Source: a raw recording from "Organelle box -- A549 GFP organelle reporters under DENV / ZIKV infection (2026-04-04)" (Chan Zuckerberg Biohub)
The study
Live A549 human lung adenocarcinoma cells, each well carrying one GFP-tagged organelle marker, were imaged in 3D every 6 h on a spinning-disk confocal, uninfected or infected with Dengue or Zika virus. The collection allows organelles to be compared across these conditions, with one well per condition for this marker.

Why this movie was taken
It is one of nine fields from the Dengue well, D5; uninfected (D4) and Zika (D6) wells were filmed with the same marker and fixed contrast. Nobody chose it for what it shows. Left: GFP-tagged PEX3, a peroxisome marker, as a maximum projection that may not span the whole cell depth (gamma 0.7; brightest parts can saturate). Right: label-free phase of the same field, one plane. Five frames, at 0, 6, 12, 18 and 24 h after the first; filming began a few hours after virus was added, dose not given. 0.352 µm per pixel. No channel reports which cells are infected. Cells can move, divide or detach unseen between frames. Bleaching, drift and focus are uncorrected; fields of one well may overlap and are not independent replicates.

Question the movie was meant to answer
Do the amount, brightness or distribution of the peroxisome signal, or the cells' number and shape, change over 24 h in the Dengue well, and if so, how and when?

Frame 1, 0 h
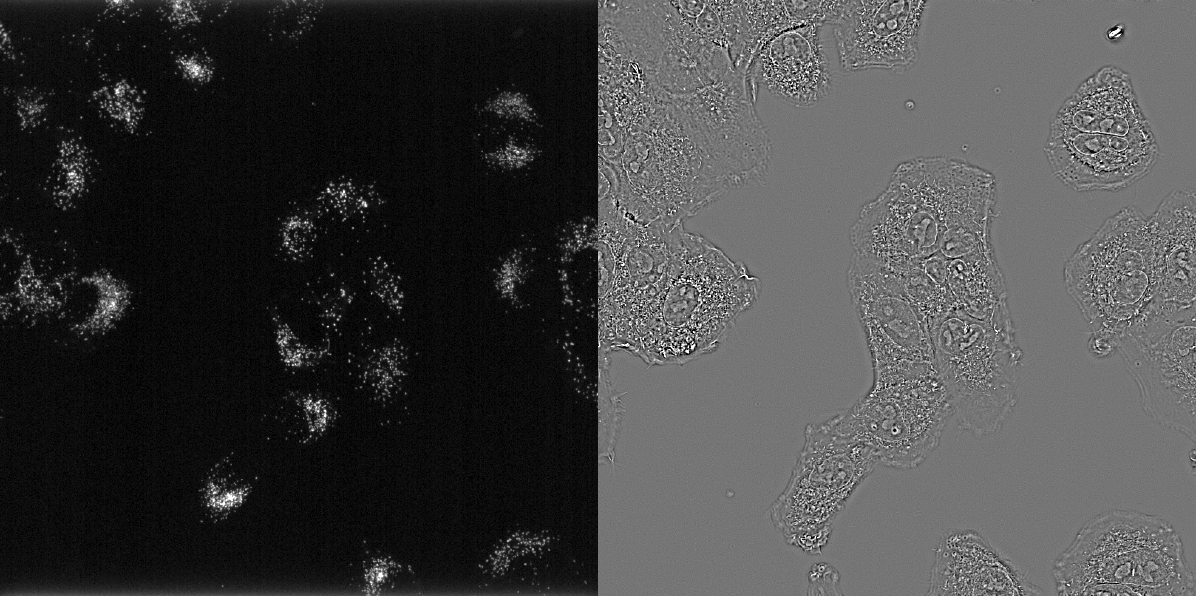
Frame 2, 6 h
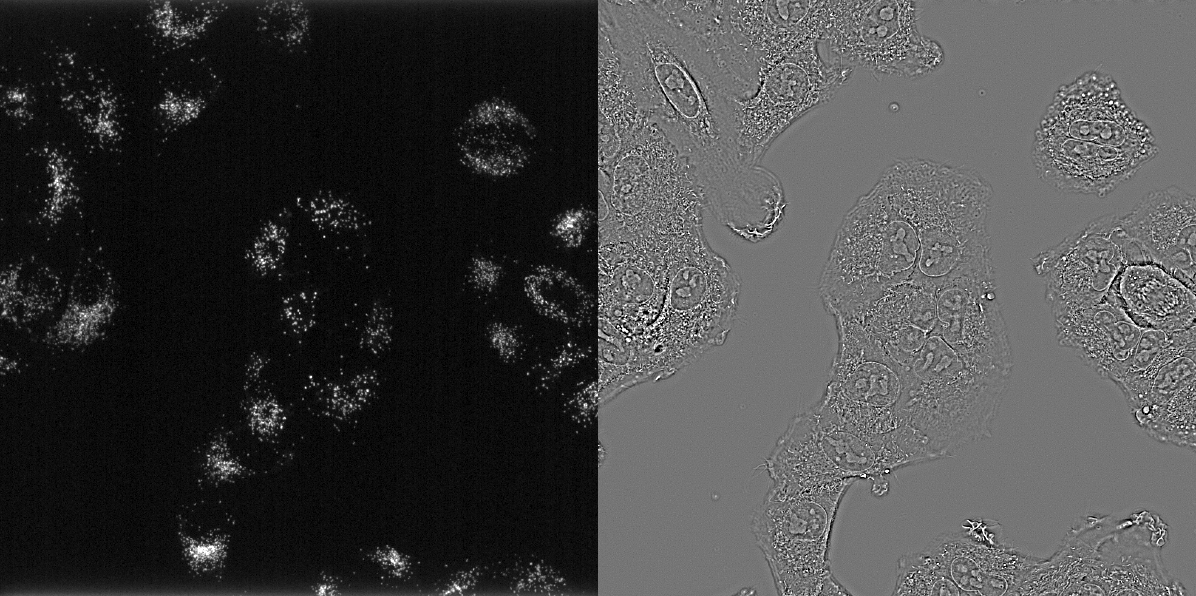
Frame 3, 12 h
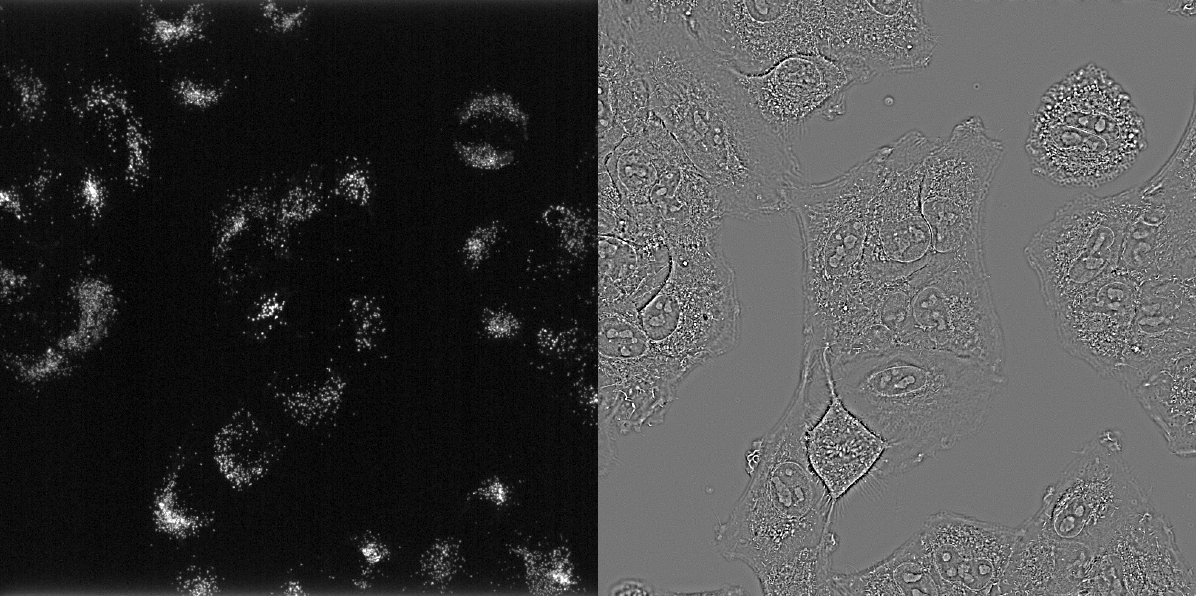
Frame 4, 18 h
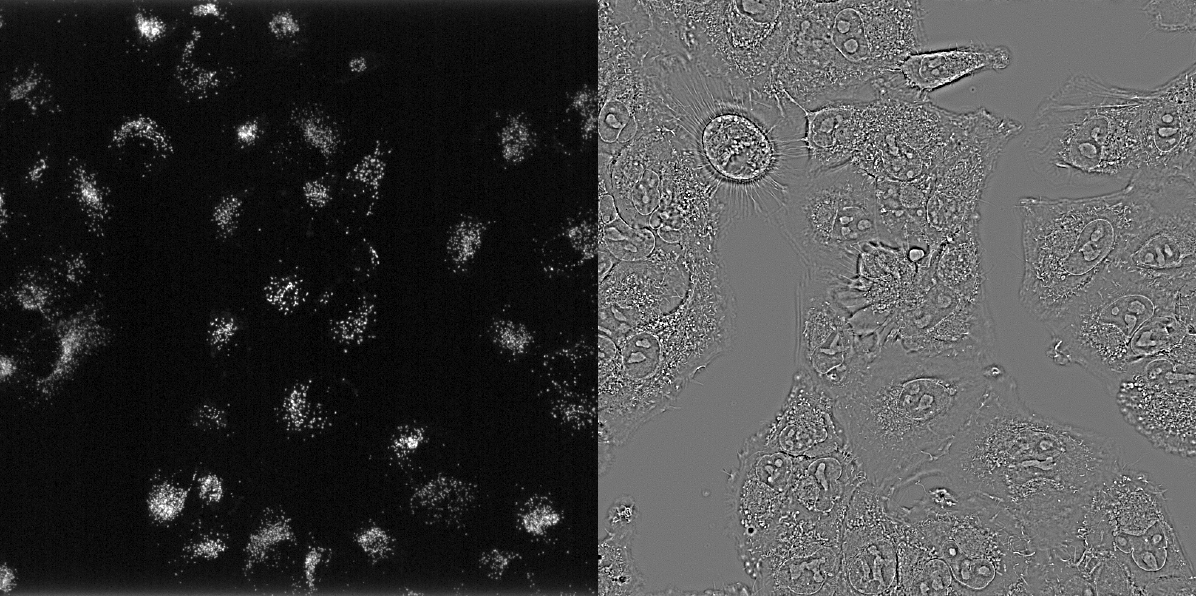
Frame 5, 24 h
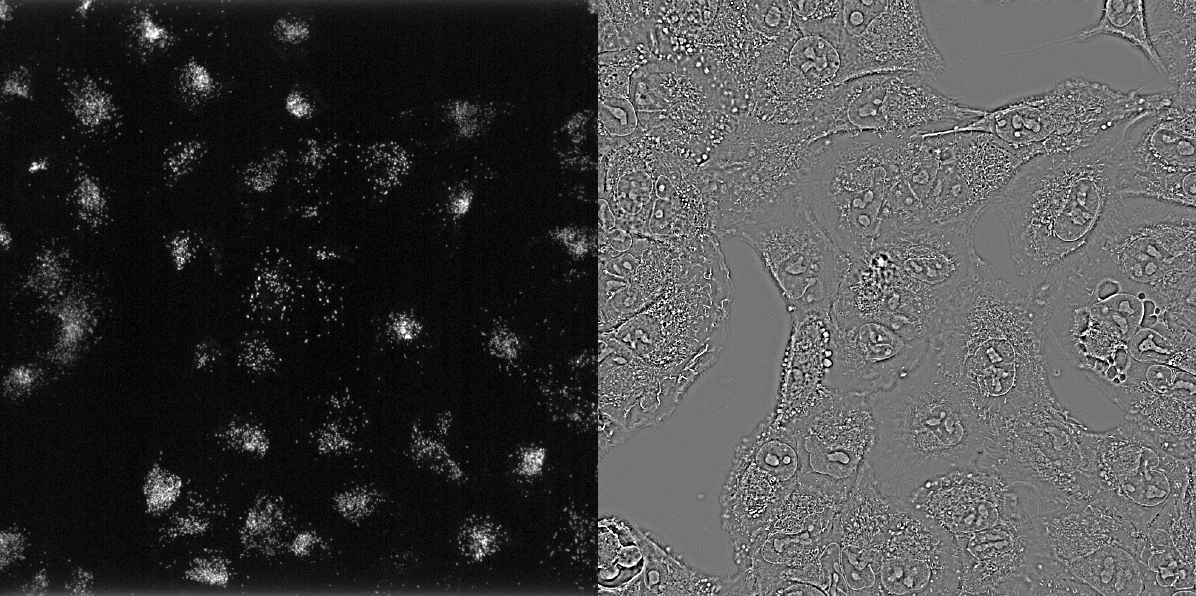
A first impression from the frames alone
Peroxisomes are strongly one-sided in two separate mitotic cells. Seen: in the 12 h cell the PEX3 puncta form an open C with most signal on one side of the chromosome plate, and in the 18 h cell most puncta form one arc beside the chromosome mass. The mitotic cell at 6 h instead has a ring around its rosette. Established: in HEK293 and HeLa cells peroxisomes gather at both spindle poles in metaphase, which shares them equally [PMC2633614]. Inference: the earlier polarised juxtanuclear cap may survive into mitosis, giving daughters unequal peroxisome numbers. Viewing angle, mitotic stage or incomplete depth in the projection could also produce an arc. Infection need not be involved.

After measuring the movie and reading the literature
Peroxisomes sit one-sided in some dividing cells
In 2 of 7 clearly dividing lung cancer cells the peroxisomes in a flattened image lay mostly on one side of the chromosomes by every measure used, but whether this is true in depth, or gives the daughter cells unequal shares, could not be tested.

What matters most cannot be tested here: whether peroxisomes are one-sided in depth, and whether daughters inherit unequal shares. The movies hold a maximum projection every 6 h, no spindle label and no traceable daughters.

When a human cell divides, its peroxisomes must be shared. In HEK293 and HeLa cells they gather at both spindle poles (PMC2633614). The first reader saw two dividing A549 cells where they seemed to lie on one side.

What is seen: the 18 h cell is one-sided by both signal and counted puncta, whichever nearby point is taken as the chromosome centre. The 12 h cell is lopsided by signal but not by count. Its plate is horizontal, so daughters would lie above and below; the split across it is 67-76% by signal and 52-59% by count, and the larger bias, 81% to the left, runs mostly along the plate. The observation is partly confirmed: one of two cells by both measures.

Across this movie and five others, 4 of 11 mitotic or probably mitotic cells are one-sided by both measures, and 2 of 7 with clear chromosomes. By signal alone 9 of 11 pass, but that includes a bipolar cell, so signal alone is too permissive. By count alone 6 of 11 fail. One uninfected plate-like cell is even (R 0.05), so the measure does not invent polarity. All four passing cells are in infected wells and none of three uninfected cells passes, yet the comparison is not significant (p 0.085, or 0.23 with clear chromosomes), stages are unmatched and each condition has one well.

The cause is inferred. Two interphase caps score 0.87 and 0.96 in the same assay, so a cap only partly dispersed in early mitosis would give such arcs. But I measured only two caps and followed no cell into mitosis. A tilted spindle or a projection missing part of a tall rounded cell could produce the same picture by itself.

Unequal inheritance is not shown. Four contacting pairs, possibly sisters, gave signal ratios of 1.25 to 1.46 in three, against the idea, and 2.6 in one beside a bright neighbour, with near-equal puncta of 40 and 44.

No paper accompanies the data. Equal polar sharing (PMC2633614) and unequal total content in a subset of mammary divisions (PMC12033372) are both in print; Asare 2017 could not be opened. What remains is a projected one-sided arc in a few A549 mitoses. The existing z-stacks, then frequent imaging with a spindle label, would decide it.

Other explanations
(1) Projection or tilt artefact (about 35%): the maximum projection may miss part of a tall rounded cell, or a tilted spindle may stack its poles; either alone could produce an arc. For: the record allows an incomplete depth. Against: arcs also occur in less rounded cells. Needs the z-stacks; cannot be run.
(2) Reproducible unequal inheritance (about 8%). For: one contacting pair in an uninfected well has signal 127 vs 48, 2.6-fold. Against: that pair has 40 vs 44 puncta, unproven sisterhood, and a bright neighbour; three other pairs differ only 1.25-1.46-fold; no daughters of the two named cells can be identified.
(3) Infection effect (about 5%). For: all 4 cells passing both measures are in infected wells. Against: intensity R in 8 infected-well vs 3 uninfected cells gives exact p 0.085, or 0.23 for 4 vs 3 with clear chromosomes; stages unmatched, one well per condition, cells not independent or randomly chosen.

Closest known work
Nearest: PMC2633614 (opened, passages): peroxisomes cluster at both spindle poles in HEK293 metaphase and in HeLa at all stages, said to ensure equal inheritance; in NIH3T3 only from late anaphase. It notes the older view of stochastic distribution. Same: peroxisomes in mitotic cultured cells. Differs: two clusters, no one-sided arc in the passages, not A549.
PMC12033372 (opened, passages): total peroxisomal content is asymmetrically apportioned in a subset of mouse mammary luminal and basal divisions (the text cites its Supplementary Fig. 2d, not seen). Same: possible unequal share. Differs: primary epithelium, measured in daughters.
PMC6664238 (opened, passages): review; peroxisomes at spindle poles, mislocalised after PEX11b loss (Asare 2017).
PMC5333555 (Asare 2017): tried, not available. PMC5888202 and PMC10397058 (opened, passages): cite it, no one-sided mitotic case. PMC2975642 (opened, passages): nothing relevant.
Left as new: only a projected one-sided arc in a few A549 mitoses.

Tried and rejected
Puncta counts alone: detection merges crowded puncta, so intensity was added. Intensity alone: its random-placement limit treats puncta as independent, and the bipolar uninfected_6 18 h cell also exceeds it (0.43 vs 0.38; 8/9 centres), so passing by intensity does not prove one-sidedness; both measures were therefore required. Following daughters: caps near the 12 h cell's position at 18 h (integrated 386, 166, 34, 187) cannot be assigned to it; same for the 18 h cell at 24 h. Saturation and duplicated frames rejected. Cells with an intact nucleus or unclear stage excluded by eye. Infection comparison not significant.

